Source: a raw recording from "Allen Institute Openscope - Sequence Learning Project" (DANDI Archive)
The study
Head-fixed mice on a running wheel passively watch three 2 s greyscale natural movie clips (A, B, C) while a two-photon microscope images four visual cortical areas at two depths each. Random-order sessions come before and after training sessions with the fixed order A-B-C. The study asks whether cortical neurons come to predict a learned sequence.

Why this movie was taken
It is one of many recordings in the collection, not chosen for what it shows, and may be uneventful. It is from a training session (repeats 260-270 of 500; two earlier training sessions on record), 26 min in. Awake male mouse, 132 days old, Cux2-CreERT2;Camk2a-tTA;Ai93; posteromedial visual cortex (PM), 267 µm deep. GCaMP6f in upper-layer excitatory neurons brightens when a cell fires. Left: fluorescence. Right: same field as dF/F against each pixel's median in this clip, 0 to +32%. Flickering speckle is noise. 142 frames over 59.33 s, about 0.42 s each (4 raw frames averaged, so faster changes are blurred); 1.21 µm pixels; smoothed, motion-corrected by the authors. Clips run back to back: A starts at -1.2, 4.8, 10.8 s and so on every 6 s; B and C follow 2 and 4 s later. Running: 0-2 cm/s until 57 s, then about 10.

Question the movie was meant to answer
Which cells, if any, change brightness, when, and is there any relation to the clips or running?

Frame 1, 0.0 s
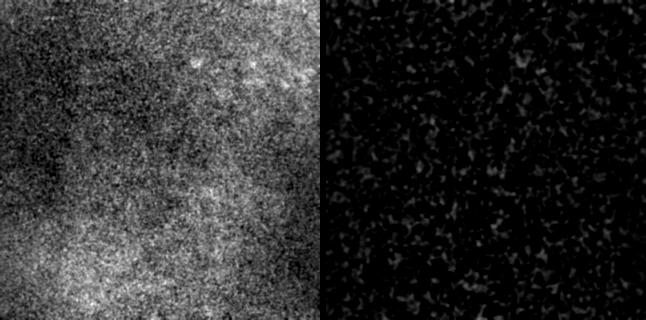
The excitatory neurons here, in upper-layer cortex of area PM, carry GCaMP6f. When one fires, calcium enters through voltage-gated channels, binds the sensor's calmodulin domain and raises its fluorescence within tens of milliseconds; the signal then decays over several hundred milliseconds, so a 0.42 s frame can register a burst but not its individual spikes. PM is a higher visual area that receives input from primary visual cortex and from other cortical and thalamic sources, and in other work its cells respond to moving patterns and are often modulated by running. After many fixed A-B-C repeats, a cell could follow the image content of one clip, anticipate the next, or follow the animal's behavioural state; with order fixed, the first two are hard to separate here.

At this moment the mouse is nearly still, about 1.2 s into clip A, and the population looks quiet. Baseline fluorescence is diffuse, probably from out-of-focus neuropil and dim somata, with uneven patches that may reflect expression or overlying vessels. A few compact bright spots could be somata or processes. One, in the upper part of the field, stands modestly above its own median and may be weakly active or just in better focus; no cell is clearly responding to the clip yet.

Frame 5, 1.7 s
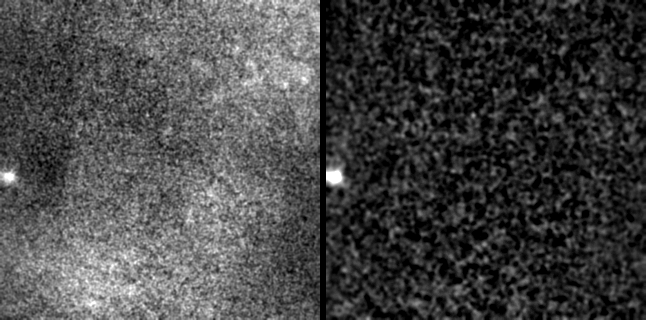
One excitatory neuron at the left edge of the field has fired, probably a burst. Its GCaMP6f signal is absent through 0.8 s, partial at 1.3 s and above the top of the dF/F scale by 1.7 s. A steep rise in a compact, soma-sized spot fits calcium entering with closely spaced spikes, faster than the sensor's slow decay clears. Other landmarks hold their places, so sideways motion is unlikely to have carried it into view. The rise begins within about 0.5 s of clip B's onset at 0.8 s, while the mouse is nearly still. It could be driven by B's images or be spontaneous; one repeat cannot tell.

Diffuse signal dips below its median, then rises field-wide after B starts: perhaps shared neuropil activity, though axial movement or screen light could do the same.

The weak upper spot is still up at 0.4 s and fades after 0.8 s, as the tail of a weak transient would.

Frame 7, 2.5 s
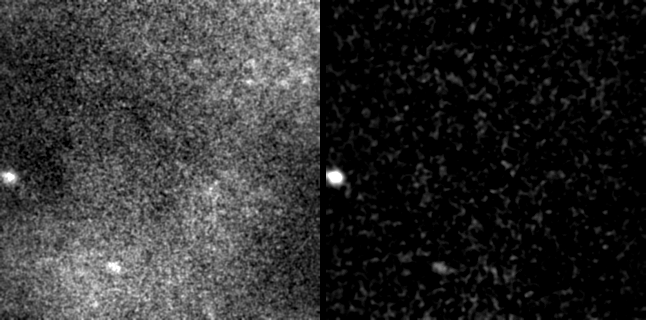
The edge neuron is still calcium-loaded late in clip B. Its GCaMP6f signal stays above the top of the dF/F scale at 1.7, 2.1 and 2.5 s, long enough that further spikes have probably topped it up, although a very large first burst could also decay slowly from above the ceiling. Because the scale saturates, its peak is hidden.

A second, soma-sized cell in the lower part of the field becomes weakly active. It is faintly visible in fluorescence at 2.1 s, but clears its median in dF/F only at 2.5 s, probably after a few spikes. It lags the edge neuron by about a second, so the two do not share one onset.

The diffuse signal drops across the field at 2.5 s while both cells stay bright. Neuropil input may have quietened, but a small axial shift or a change in screen light could also dim the background, and an axial shift might add to the second cell's apparent rise.

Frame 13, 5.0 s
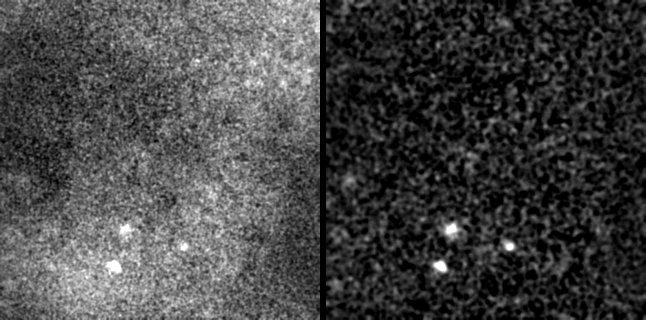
Activity passes from the edge neuron to a different, small set of excitatory cells. The edge neuron probably stops or sharply reduces firing around the B-to-C change at 2.8 s: its GCaMP6f signal is still saturated at 2.9 s, then falls through 3.4 and 3.8 s to near baseline by 4.6 s, as calcium is cleared and the sensor releases it. A separate source about 23 µm from it, also cut by the left edge, brightens late in C, at 4.2-4.6 s.

The lower cell had faded close to its median by 2.9-3.4 s, so its 2.5 s rise was brief and tentative. A neighbour just above it now leads, emerging at 3.8 s, and the lower cell follows at 4.2 s and saturates by 4.6 s. The neighbour weakens, then brightens again at 5.0 s, suggesting renewed spiking. A third, smaller source joins only at 5.0 s.

The lower cell, its neighbour and the second left-edge source all begin during clip C, before A's 4.8 s onset; frame averaging leaves the third lower source ambiguous. C's images, expectation of A or spontaneous firing could explain them, and only repeats can help. Diffuse signal also rises again after C's onset and jumps at A's, so its rise is not peculiar to B. The mouse remains nearly still, so running is an unlikely trigger.

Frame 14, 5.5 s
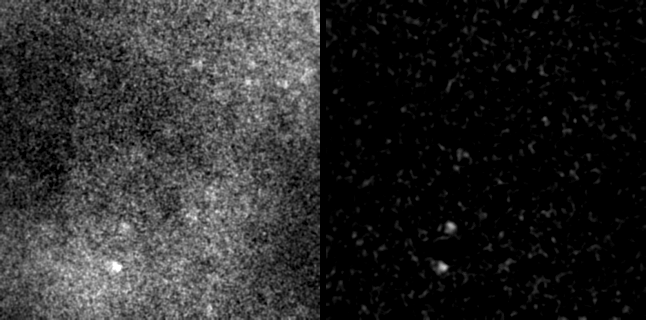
The three active sources lose signal together about 0.7 s into clip A, so the lower cell and its neighbour have probably slowed or stopped firing and are clearing calcium. Both drop from bright peaks to partial dF/F and remain visible, as expected partway through GCaMP6f's decay. Their true loss of calcium is probably smaller than it looks, because the diffuse signal also falls across the field, lowering everything at once.

The third, smaller source vanishes within one frame. A very brief transient could do this, but so could a slight axial shift taking a thin process or the edge of a soma out of focus. A shift would also help explain the field-wide drop, as would quieter neuropil or a change in screen light at the A clip. I therefore hold the third source's "joining" at 5.0 s more loosely: it may not have been a new burst.

No new cell clearly responds to A's opening, and the mouse remains nearly still.

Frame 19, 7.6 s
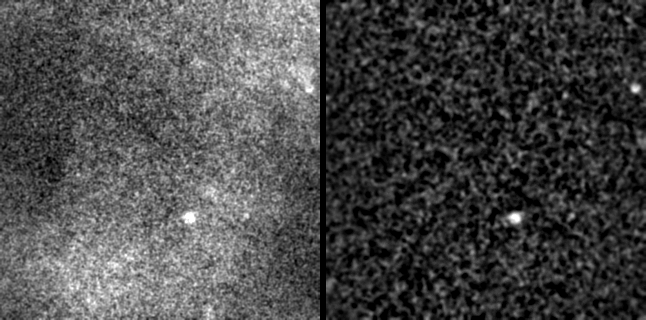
A different excitatory neuron, in the lower-middle of the field, now fires strongly as clip A gives way to B. Its GCaMP6f signal is absent at 6.7 s, saturated at 7.2 s and already slightly smaller at 7.6 s, which fits a short, dense burst within about 0.4 s of B's 6.8 s onset, followed by early calcium clearance. It gave no response during the first B, so B's images may drive it unreliably, or the timing may be chance.

A compact source near the right edge joins at 7.6 s, about 0.8 s into B. It lies on the opposite side of the field from the edge neuron that fired at 1.7 s, so it is a different structure. That neuron stays silent in this B, so its first response has not been repeated.

The lower cell and its neighbour fade to near baseline by 6.3 s, completing their decay. Diffuse signal again rises field-wide after B begins, but it also jumped at A's onset at 5.0 s, so shared neuropil input, screen light and axial movement all remain possible. Running stays negligible.

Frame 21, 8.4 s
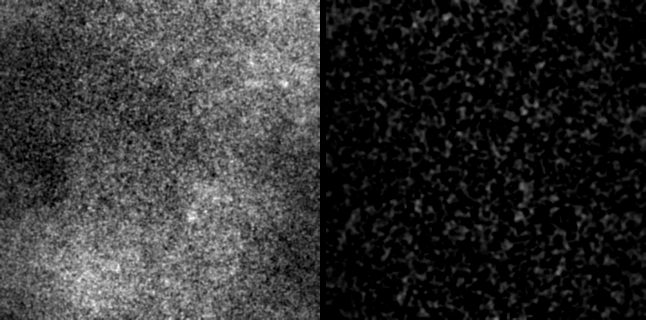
The lower-middle neuron has probably stopped firing and is clearing its calcium. Its GCaMP6f signal shrinks at 8.0 s and is lost in the speckle by 8.4 s, 1.6 s into clip B, leaving only a faint spot in raw fluorescence. That pace suits GCaMP6f after a short burst, but the diffuse signal also falls across the field and probably hides the end of the decay.

The source near the right edge is almost gone by 8.0 s, after a single clear frame. Meanwhile, two nearby spots with no matching dF/F rise reappear in fluorescence, as resting structures would on returning to focus. Cells keep their places, so sideways motion is not the cause. The right-edge flash could be a brief transient in a small soma or process, or a structure shifted slightly in depth, and one frame cannot decide.

No new cell activates late in B while the mouse stays nearly still.

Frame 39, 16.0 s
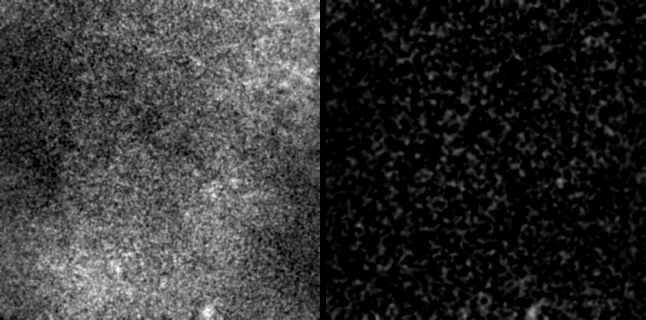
The lower-middle neuron has fired again at nearly the same phase of clip B, now the strongest hint of clip locking. Its GCaMP6f signal is already saturated at 13.0 s, 0.2 s into B, in the spot where its fluorescence faded at 8.4 s, and is back at baseline dF/F by 14.7 s. Having responded to this B and the last, but not to the first, it may be unreliably driven by B's images. Learned timing or chance remain possible.

A source at the right edge is weakly active at 10.5-10.9 s, across the change from C to A. A thin, beaded line brightens at 13.5 s, probably a dendrite carrying calcium, whose parent soma is not identifiable. A weak upper source follows at 14.7-15.1 s, around the change from B to C. A source at the lower edge rises at 15.1 s, saturates at 15.6 s during C and is fading by 16.0 s, as a brief burst would.

Diffuse signal rises after B's onset for a third time, but it also rises after both C onsets and, for one frame, at A's. The rise in this B adds about the same absolute brightness over dim and bright tissue, which fits stray screen light better than neuropil calcium. Running stays negligible.

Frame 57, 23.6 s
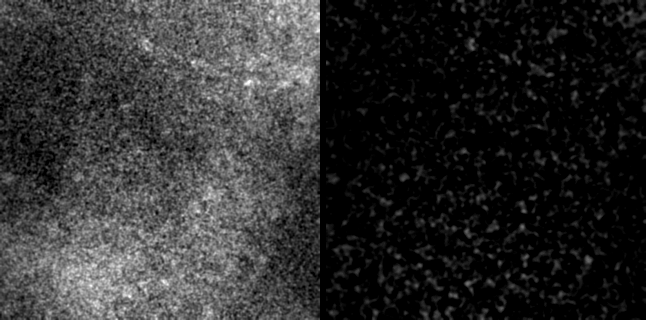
A new excitatory neuron in the upper part of the field fires as clip A opens and probably keeps firing through most of it. Its GCaMP6f signal is absent at 16.4 s, saturated at 16.8 s, the frame of A's onset, stays strong through 18.1 s and is only a trace by 18.5 s. It was silent in the earlier As and is not evident 0.8 s into the next, at 23.6 s, so it is not a consistent A response.

The lower-middle neuron shows no transient anywhere in the B that starts at 18.8 s, which weakens the B-locking idea. The edge neuron from 1.7 s now fires again in the same place. It saturates by 20.2 s, 1.4 s into B, falls to a weak signal by 21.0 s, then brightens strongly at 21.5-21.9 s, 0.7-1.1 s into C, before fading by about 23.1 s. That looks like two bursts spanning the B-to-C change, later in B than before.

The lower-edge source brightens again at 19.4-19.8 s, in B rather than C, so it follows no fixed phase. An upper-right spot is briefly up at 22.3 s and a faint beaded process appears at 23.6 s, perhaps a dendrite or a focus change. Diffuse signal rises in B a fourth time, drops sharply at 20.6 s and rises again in C. Its equal rise over dim and bright tissue again favours screen light. The mouse remains nearly still.

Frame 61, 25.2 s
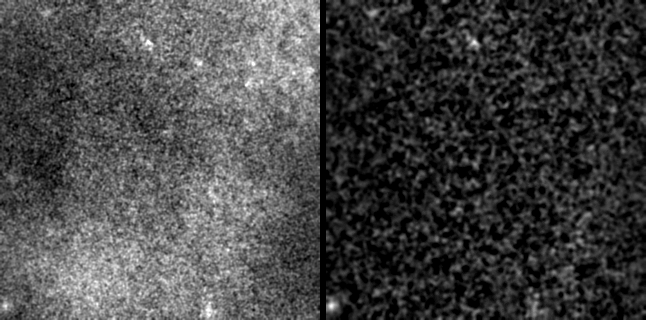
A source at the lower-left corner probably begins firing around the change from clip A to B: its GCaMP6f signal emerges at 24.8 s, near B's onset, and is stronger at 25.2 s. A rise over two frames fits calcium building up with successive spikes, but frame averaging cannot show whether spiking began just before or after the change.

An upper spot and a weaker lower-edge source also brighten at 25.2 s. Some of this may be a focus change, because a bright spot at the upper-right edge fades as the upper beaded structures sharpen. The lower-middle neuron has no strong transient 0.4 s into B, so B-locking gains no support, though it could still fire later.

Diffuse signal is lowest late in A, at 24.4 s, then jumps field-wide after B starts, for a fifth time. That recurrence strengthens the clip link, but synchronous neuropil input, screen light and axial movement remain possible. Running stays negligible, so locomotion is an unlikely cause.

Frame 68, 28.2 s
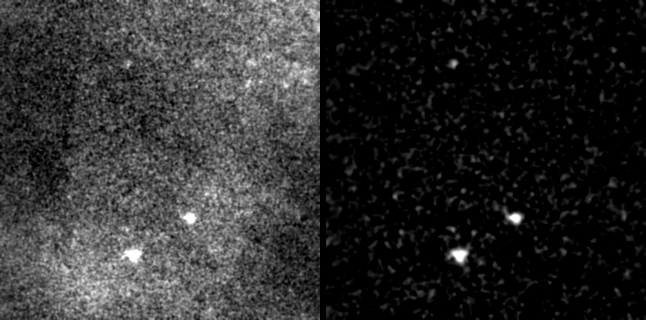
Two excitatory neurons in the lower half of the field fire strongly around clip C. The first is the lower-middle neuron, in the same spot as at 7.2 and 13.0 s. Its GCaMP6f signal is faint at 26.1 s and strong by 26.5 s, so it starts late in B, before C's 26.8 s onset. Its calcium partly clears by 27.8 s, then saturates again at 28.2 s, so it has probably fired a second burst in C. It therefore fires in a third B of five, but more than a second later in the clip, which loosens any locking to B's early images.

The second shows barely a trace at 27.8 s and saturates by 28.2 s, 1.4 s into C. It lies about 30 µm from both the lower cell and the neighbour active at 4.2 s, so it is a different neuron and the earlier pair has not fired together again. Diffuse signal drops at 28.2 s, so neither rise is field-wide.

The lower-edge source peaks at 25.7 s and is lost by 26.9 s; the corner source also fades. A small upper source, in the place of the one at 14.7 s, appears at 27.4 s in C and is weaker by 28.2 s. Running stays negligible.

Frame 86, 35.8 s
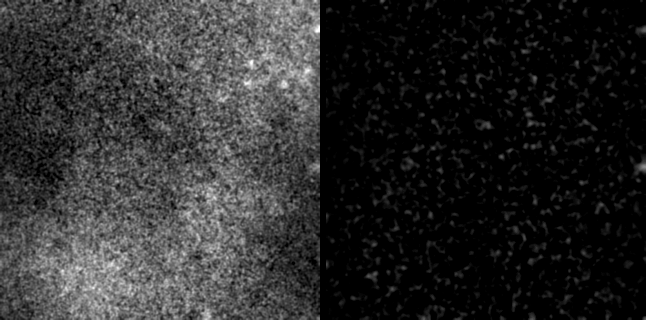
Activity in the upper-layer neurons passes from cell to cell, and the two neurons active during clip C are back near baseline dF/F by 29.5 s. The lower cell from 4.6 s then fires again in its old place: faint from 29.0 s, saturated by 30.3 s, 1.5 s into clip A, and fading through 32.0 s. It fired late in C before and late in A now, so it follows neither clip.

A right-edge source, in the place of the one at 10.5 s, is strong at 29.5-29.9 s, 0.7-1.1 s into A. It returns at 34.5 s, late in C, and saturates at 34.9 s, just after the next A begins, fading by 35.8 s. Three appearances around the C-to-A change or early A hint at A-related firing. Another right-side neuron is active at 29.9-30.3 s, weak by 32.0 s and saturated at 33.2 s, 0.4 s into C, probably a fresh burst. An upper-right spot and a source at the upper-right edge also brighten near 34.9 s; no sideways motion accompanies them, but a focus change could contribute. The left-edge source that was active at 4.2 s returns weakly at 34.1-34.5 s, again late in C.

Diffuse signal is high in B for a sixth time, falls by 32.8 s, rises again in C and spikes at both A onsets, so it follows clip onsets. Its rise in B is again equal over dim and bright tissue, as stray screen light would be. Running remains negligible.

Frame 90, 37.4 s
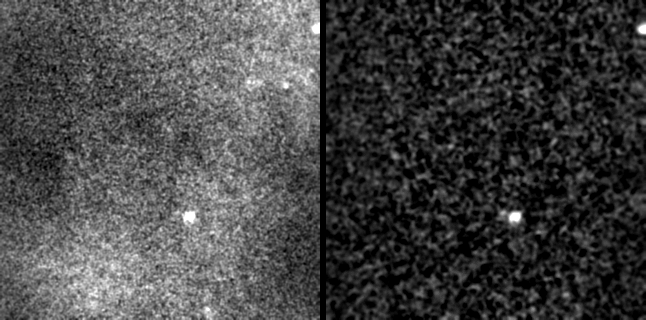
Two excitatory neurons fire strongly, one on each side of the change from clip A to B. The source at the upper-right edge is weak at 35.8 s, saturates by 36.2 s, 1.4 s into A, and stays saturated or nearly so through 37.4 s. It rises while diffuse signal is low, so it is not following the background, and continued spiking has probably kept it loaded.

The lower-middle neuron has no dF/F signal at 36.6 s and saturates at 37.0 s, around B's 36.8 s onset, in the same place as its earlier bursts. This is its third response within about 0.4 s of B's onset, after 7.2 and 13.0 s, which partly revives the clip-locking idea, though it was silent early in four of the seven Bs so far. Its brief elongation at 37.0 s could be calcium in a proximal dendrite or a slight focus change, since an upper-right process also sharpens then. That process includes the compact right-edge spot that flashed early in B at 7.6 s.

The lower right-edge source decays by 36.6 s. Diffuse signal bottoms late in A and rises in B for a seventh time, by about the same amount over dim and bright tissue, again favouring screen light over neural input. Running stays negligible.

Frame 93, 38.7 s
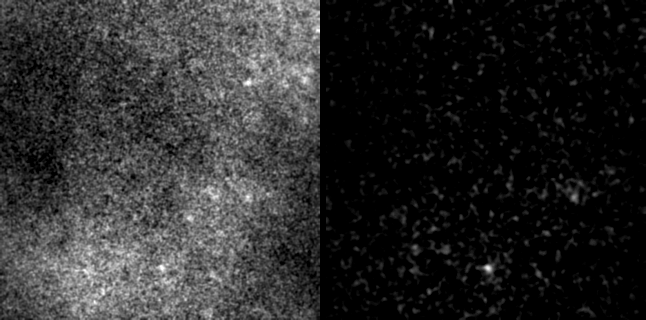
Both neurons from the last note have probably stopped or sharply reduced firing, and their calcium clears during clip B. The lower-middle cell's GCaMP6f signal drops from saturation at 37.4 s to partial at 37.9 s, leaves a trace at 38.3 s and reaches baseline dF/F by 38.7 s, a pace that fits the sensor's decay after a short burst. The upper-right edge source falls faster, weak by 37.9 s and gone by 38.3 s. The tissue does not shift sideways then, so this is probably calcium clearance or a slight focus change.

A new compact source in the lower part of the field appears at 38.7 s, at the end of B. It rises while diffuse signal falls sharply, so it probably reflects a small burst, though a focus shift could contribute. A weaker patch to the right, faint since 38.3 s, is less certain.

Diffuse signal has now fallen before the end of every B, so its fall is as regular as its rise. Running stays negligible.

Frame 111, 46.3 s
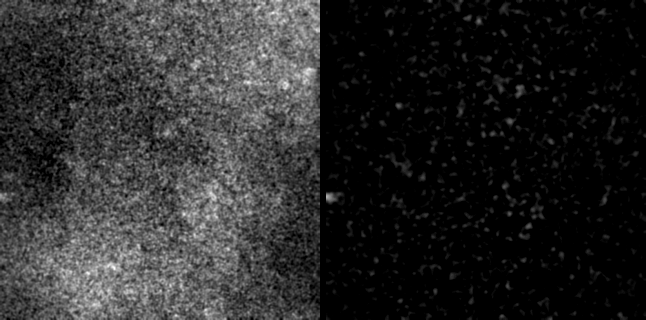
The population is sparsely active through a full A-B-C cycle, until one source at the left edge, probably a neuron, fires late in clip C. Its GCaMP6f signal is absent at 45.0 s, weak at 45.9 s and clear by 46.3 s, 1.5 s into C, while diffuse signal is low, so it is not following the background. It lies about 23 µm from the edge neuron that fired at 1.7 and 20.2-22.7 s, so it is a different cell. Its place matches the left-edge source that brightened at 4.2 s, 1.4 s into C, and weakly at 34.1 s. The recurrence hints at C-related firing or anticipation of A, but it was missing or very faint in the other Cs. The tissue does not shift sideways, so motion at the edge is an unlikely cause.

The compact lower source from late B is gone by 39.1 s, consistent with a brief burst. An upper-right spot is briefly up at 40.4 s, late in C, as at 22.3 and 34.5 s. It sits among resting bright structures, so a focus change is possible. The lower-middle neuron shows no transient in the B that starts at 42.9 s, so any B response is unreliable.

Diffuse signal bottoms late in A at 42.5 s and peaks in B for an eighth time, by the same amount over dim and bright tissue, as stray screen light would. The mouse remains nearly still, so running cannot explain this cycle.

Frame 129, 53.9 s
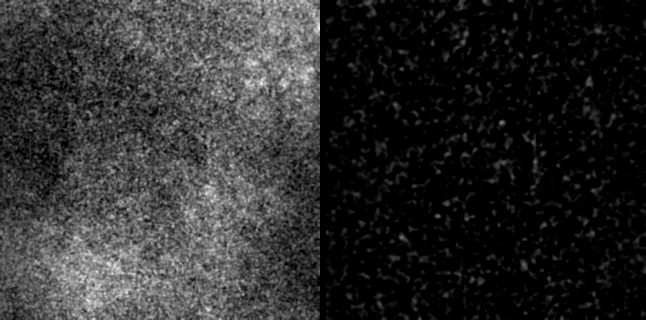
The left-edge source, probably a neuron, is active again late in clip C, making it the best current candidate for clip-related firing. Its GCaMP6f signal, clear at 46.3 s, is gone by 47.1 s and absent at 51.3 s. It returns in the same place at 51.8 s, 1.0 s into C, peaks at 52.2-52.6 s and is lost again by 53.4 s. It peaks while diffuse signal is at its lowest, so it is not following the background. C's images or expectation of A could drive it, but recurrence is incomplete.

The lower cell from 4.6 and 30.3 s probably fires a brief burst around A's onset: its spot, faint in fluorescence at 46.3 s, brightens at 47.5 s, 0.7 s into A, then returns to baseline dF/F by 48.8 s. Early in B, the compact source near the right edge that flashed at 7.6 s brightens at 49.2 s, 0.3 s after onset. It was also weakly up early in several other Bs, a second candidate for clip-related firing. A short process at the top of the field lights up for one frame at 49.7 s, probably a dendrite.

Diffuse signal rises in B for a ninth time, falls by 50.5 s and rises again in C, so it restarts with each clip. A faint line at 53.9 s may be a dendrite or shifted vessel edge. Running stays negligible.

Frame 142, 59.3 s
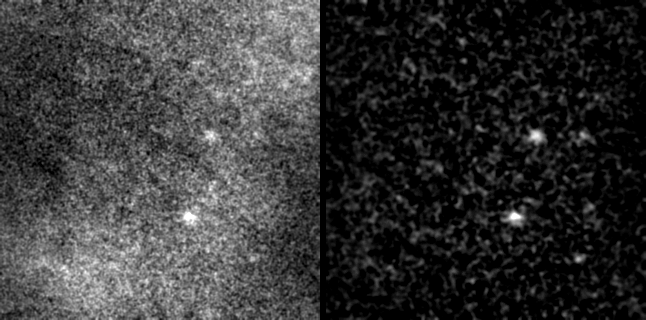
Several excitatory neurons become active around the time running starts at 57 s, but one onset cannot link them to locomotion. An upper-right neuron, not seen firing before, appears at 56.8 s, around C's onset and the first steps, saturates at 57.2 s and fades by 58.1 s. The lower-middle neuron has no dF/F signal at 57.6 s, is strong by 58.1 s, 1.2 s into clip C, and stays strong at 59.3 s, 0.4 s into A, so it has probably kept firing. It is the cell that fired early in B at 7.2, 13.0 and 37.0 s, so its timing is not fixed to B.

A central neuron fires before running, 0.7 s into B, is decaying by 56.4 s and gone by 57.6 s. It brightens again at 58.9 s, around the change from C to A, so it is not tied to one clip either. The mouse's arousal or running could have promoted these bursts; the tissue shows no sideways shift, although running can also change focus.

The left-edge source shows only a faint trace at 58.5 s, late in C, adding little support for clip locking.

Diffuse signal rises in B for a tenth time, before running, and again at C and A. It remains the most regular clip-related change, but its equal size over dim and bright tissue marks it as probably screen light.

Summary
Upper-layer excitatory neurons in PM carry GCaMP6f, which brightens as spiking admits calcium and dims as calcium is cleared. Over ten A-B-C cycles, few cells were clearly active at once, and activity passed between them as transients of about one to three seconds. A left-edge neuron fired in B (1.7 s) and again across B and C (20.2-22.7 s). A lower pair fired in late C (4.2-5.0 s) and was decaying by 5.5 s; its lower member fired again in A at 30.3 and 47.5 s, without its partner. A lower-middle neuron fired five times: early in B at 7.2, 13.0 and 37.0 s, from late B into C at 26.5-28.2 s, and from late C into A at 58.1-59.3 s. A second left-edge source, about 23 µm from the edge neuron, was active only late in C, clearly at 4.2, 46.3 and 52.2 s. Diffuse signal rose at every clip onset, most and longest in B. Running began at 57 s; an upper-right neuron (57.2 s), the lower-middle neuron and a central neuron were active around then, though the last two had also fired while the mouse was still.

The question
Partly answered. The movie shows that individual cells change brightness and when: 5.5 s shows the lower pair decaying, 37.4 s the lower-middle and upper-right edge cells active, and 23.6 s a nearly quiet population. No cell followed one clip on every repeat. Two small sources kept to one phase more than expected by chance: the second left-edge source (late C, six of ten, three of them faint) and a compact right-edge spot (early B, six of ten, strong at 7.6 and 49.2 s). Both were picked from 18 sources in one minute, so they are candidates only. The lower-middle neuron favoured early B but its timing did not exceed chance. The diffuse signal followed the clips best, but is probably screen light. One running onset, just before the end (59.3 s), cannot establish a locomotion effect. With fixed order, image responses and prediction cannot be separated.

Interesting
1. Diffuse signal rose at each clip onset: a one-frame spike in A, about 1.5 s in B, shorter in C. The clip-locked part was equally large over dim and bright tissue, whereas the remaining fluctuation scaled with tissue brightness, as fluorescence should. The same profile appears in this mouse's training session 13 days earlier. Stray screen light is therefore more likely than synchronous neuropil input; stimulus light reaching the detectors is a known two-photon artefact (PMC9041195). I am fairly confident, though weak neuropil responses could hide beneath it. Record with the laser blocked, and subtract it before computing dF/F.

2. The second left-edge source fired only 1.0-1.8 s into C. It could respond to C's last images or anticipate A; it is cut by the field's edge, but no sideways motion accompanied it. My confidence in the phase is moderate, in the cause low. Align it across all 500 repeats, then see whether it fires after C in random-order sessions.

3. The lower-middle neuron burst within 0.4 s of B's onset three times, skipped other Bs, then fired in C and A around running. Its identity is secure from position. Its visual drive may depend on internal state, or its firing may be largely spontaneous; state dependence is a guess. Compare its transients with pupil size and running over the whole session.

